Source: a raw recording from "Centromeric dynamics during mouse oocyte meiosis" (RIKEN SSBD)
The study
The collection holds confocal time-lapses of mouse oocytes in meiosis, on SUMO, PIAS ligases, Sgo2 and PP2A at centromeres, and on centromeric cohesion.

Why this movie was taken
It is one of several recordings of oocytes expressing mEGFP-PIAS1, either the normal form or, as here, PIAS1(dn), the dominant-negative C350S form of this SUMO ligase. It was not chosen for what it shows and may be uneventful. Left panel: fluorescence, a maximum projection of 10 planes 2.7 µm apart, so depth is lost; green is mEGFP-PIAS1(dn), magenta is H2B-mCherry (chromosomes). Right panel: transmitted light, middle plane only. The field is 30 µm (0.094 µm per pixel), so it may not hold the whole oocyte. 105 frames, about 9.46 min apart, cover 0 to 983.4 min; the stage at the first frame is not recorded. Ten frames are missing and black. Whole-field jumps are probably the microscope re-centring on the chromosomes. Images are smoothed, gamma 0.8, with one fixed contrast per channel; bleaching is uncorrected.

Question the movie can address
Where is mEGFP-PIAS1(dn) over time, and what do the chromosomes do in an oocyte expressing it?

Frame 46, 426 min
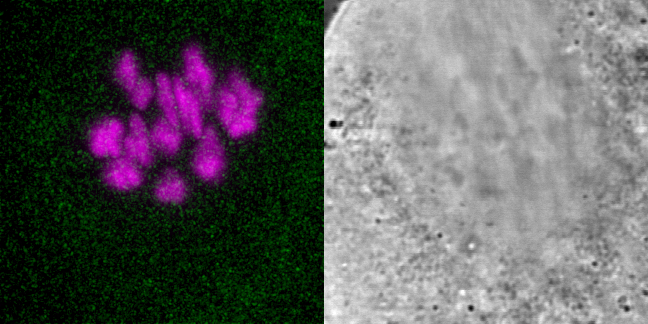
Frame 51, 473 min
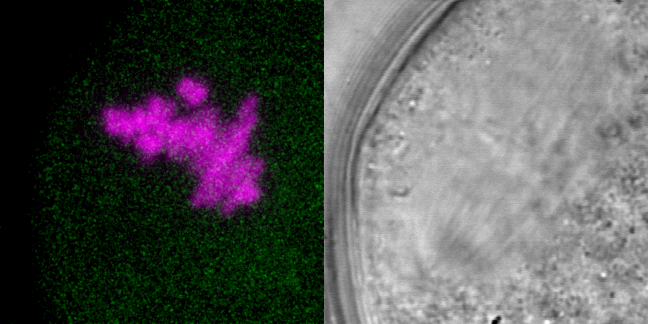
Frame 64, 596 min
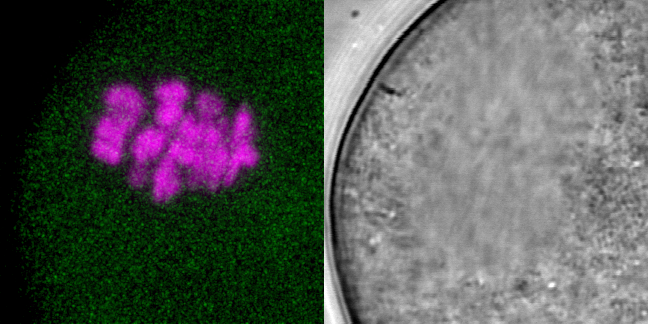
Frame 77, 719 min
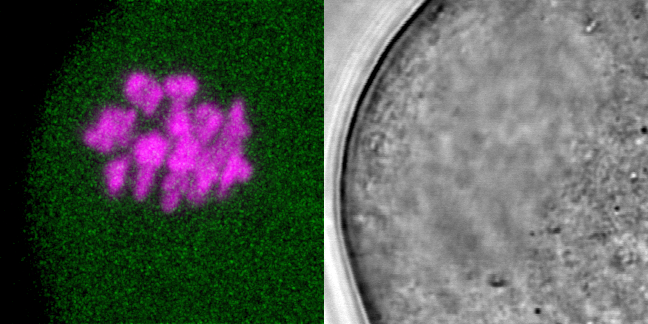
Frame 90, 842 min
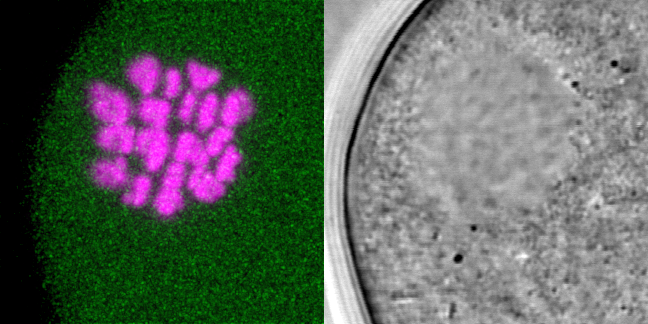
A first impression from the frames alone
Bivalents differ in shape across the plate: stout toward the cortex, slender and stretched toward the interior. Seen: from 444 to 756 min the cortex-facing bivalents are mostly rounded and separable, while those on the far side are slender, parallel and crowded. The difference survives several reorientations. Inference: spindle forces may be weaker or differently oriented on the cortical side, the spindle may be bent or splayed, or ring-type bivalents may have sorted to one side. Unequal tension within one plate could help keep a checkpoint active.

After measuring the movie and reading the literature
Rounder chromosomes near cell surface, cause unproven
In one egg cell, paired chromosomes on the side of the plate nearest the cell surface looked rounder than those on the far side in 31 of 34 frames, but the flattened image cannot tell a real difference in pulling from tilt or from ring-shaped chromosomes, and only one of the two other cells fit for comparison leaned the same way.

The missing tests come first: raw 3D stacks, kinetochores and microtubules are needed to speak of tension, and none is available. The companion test is split, one for and one against.

In first meiosis, paired homologues (bivalents) are stretched between spindle poles. The first reader saw stout bivalents on the cortex side of the plate and slender ones toward the interior. In this one oocyte the far third of the plate looks more elongated than the near third in 31 of 34 frames (2.40 versus 1.21). The effect follows the cortex axis and vanishes at right angles to it. It is less tidy than described: the top rim is stout too, middle and far thirds hardly differ (2.14 versus 2.40), coherence shows no difference at frames 59-66, and segmented aspect ratios barely differ (1.45 versus 1.50).

I first thought this was the ordinary difference between plate rim and centre. That pattern is clear at frames 30-34 and in L11 (26 of 29 frames), but in L22 it is weaker than the cortex-axis difference, and nearly absent at 67-81 (8 of 14 frames). I therefore favour shape types plus viewing angle. As the plate turns face-on, the left bivalents show ring holes and the right slender bodies become shorter, two-lobed ones (by eye). The contrast falls to 0.22 in log ratio at frames 82-105 but does not vanish. This is not proof of projection: both sides shorten, and within 44-81 length does not follow the plate's projected shape. A uniform tilt cannot explain it, since the cortex-side rim stays stout in near edge-on views; local splay or ring-type bivalents would be needed, and neither is measured in 3D.

Could the processing have produced it? Yes, in part: a maximum projection makes a bivalent pointing at the viewer look round. Saturation cannot explain the early frames.

Only two companions have suitable geometry. L11, with normal PIAS1, leans the same way (20 of 29 frames), though not specifically along the cortex axis; L27, with PIAS1(dn), leans the opposite way (1 of 6). So neither a cortex rule nor a PIAS1(dn) effect is supported, and no checkpoint link was tested.

The record is silent and the source paper was not found. The nearest paper opened, PMC12457643, reports inner bivalents stretched and outer ones not in Kif11-haploinsufficient oocytes, by 3D kinetochore distance, with no such bias in controls. What would be new is the direction toward the cortex, in one oocyte, with cause untested.

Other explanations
1. General rim-versus-inner difference, lopsidedly displayed (about 20%). For: frames 30-34 rho(area, radius) 0.58-0.83 and rho(aspect, radius) -0.51 to -0.73 in 4/4 frames; L11 inner/outer 26/29. Against: weaker at frames 36-38 (aspect rho -0.34, -0.46); in L22 the inner/outer log is only 0.19, 25/34, and 0.07, 8/14, at 67-81, where the cortex-axis log is 0.84, 14/14; slender bivalents reach the right rim. I first ranked this top; a check lowered it.
2. Lower or redirected bipolar pull at the cortex-facing rim (about 10%). For: alignment with the cortex axis, 31/34 frames, about 5 h; L11 same sign. Against: L27 opposite, 1/6 frames; gradient turned off axis at 59-66 and weak late; no 3D or kinetochore data.
3. PIAS1(dn) effect (about 3%). Against: the only PIAS1(dn) companion fit for the test, L27, is opposite; the normal-PIAS1 L11 is alike.
4. Noise, saturation or display alone, with no real shape or angle difference (about 5%). Against: unsaturated early frames, four measure thresholds agree, visible by eye.
5. Other or none of these, about 2%.

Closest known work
PMC12457643 (opened in part), Kif11-haploinsufficient mouse oocytes, EMBO Rep 2025. Same: meiosis I plate in which bivalents in one zone are stretched and in another are not, with anaphase delay or block. Differs: zones are inner/outer, not cortex/interior; measured in 3D by inter-kinetochore distance; controls had no such bias at metaphase. It cites Takenouchi et al. 2024 (not returned in a check, not opened) for earlier stretching in the inner region. Left as new, if real: an asymmetry pointing at the cortex, in one oocyte, unproven.
PMC11423871 (opened in part): meiosis II mouse spindles with curved microtubule orientation. Same: local spindle axis varies with position. Differs: meiosis II, no bivalents.
PMC6063951 (abstract only): cortical versus centre asymmetry between homologues of a bivalent in meiosis I. Differs: along the spindle axis, not across the plate.

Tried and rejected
Uniform plate tilt alone: rejected, cortex-side rim stout when near edge-on. Rim-versus-inner as the main account: demoted by a check. Watershed aspect ratios as main measure: slender touching bivalents are cut crosswise. Plate-end thickness: no difference, mixes crowding and tilt. Face-on ratio as proof of projection: not selective for the far side and absent within 44-81. Cortex tests in L29, L20, L12: unsuitable geometry. Software tracking of single bivalents: not achieved; followed by eye only in 73-91.

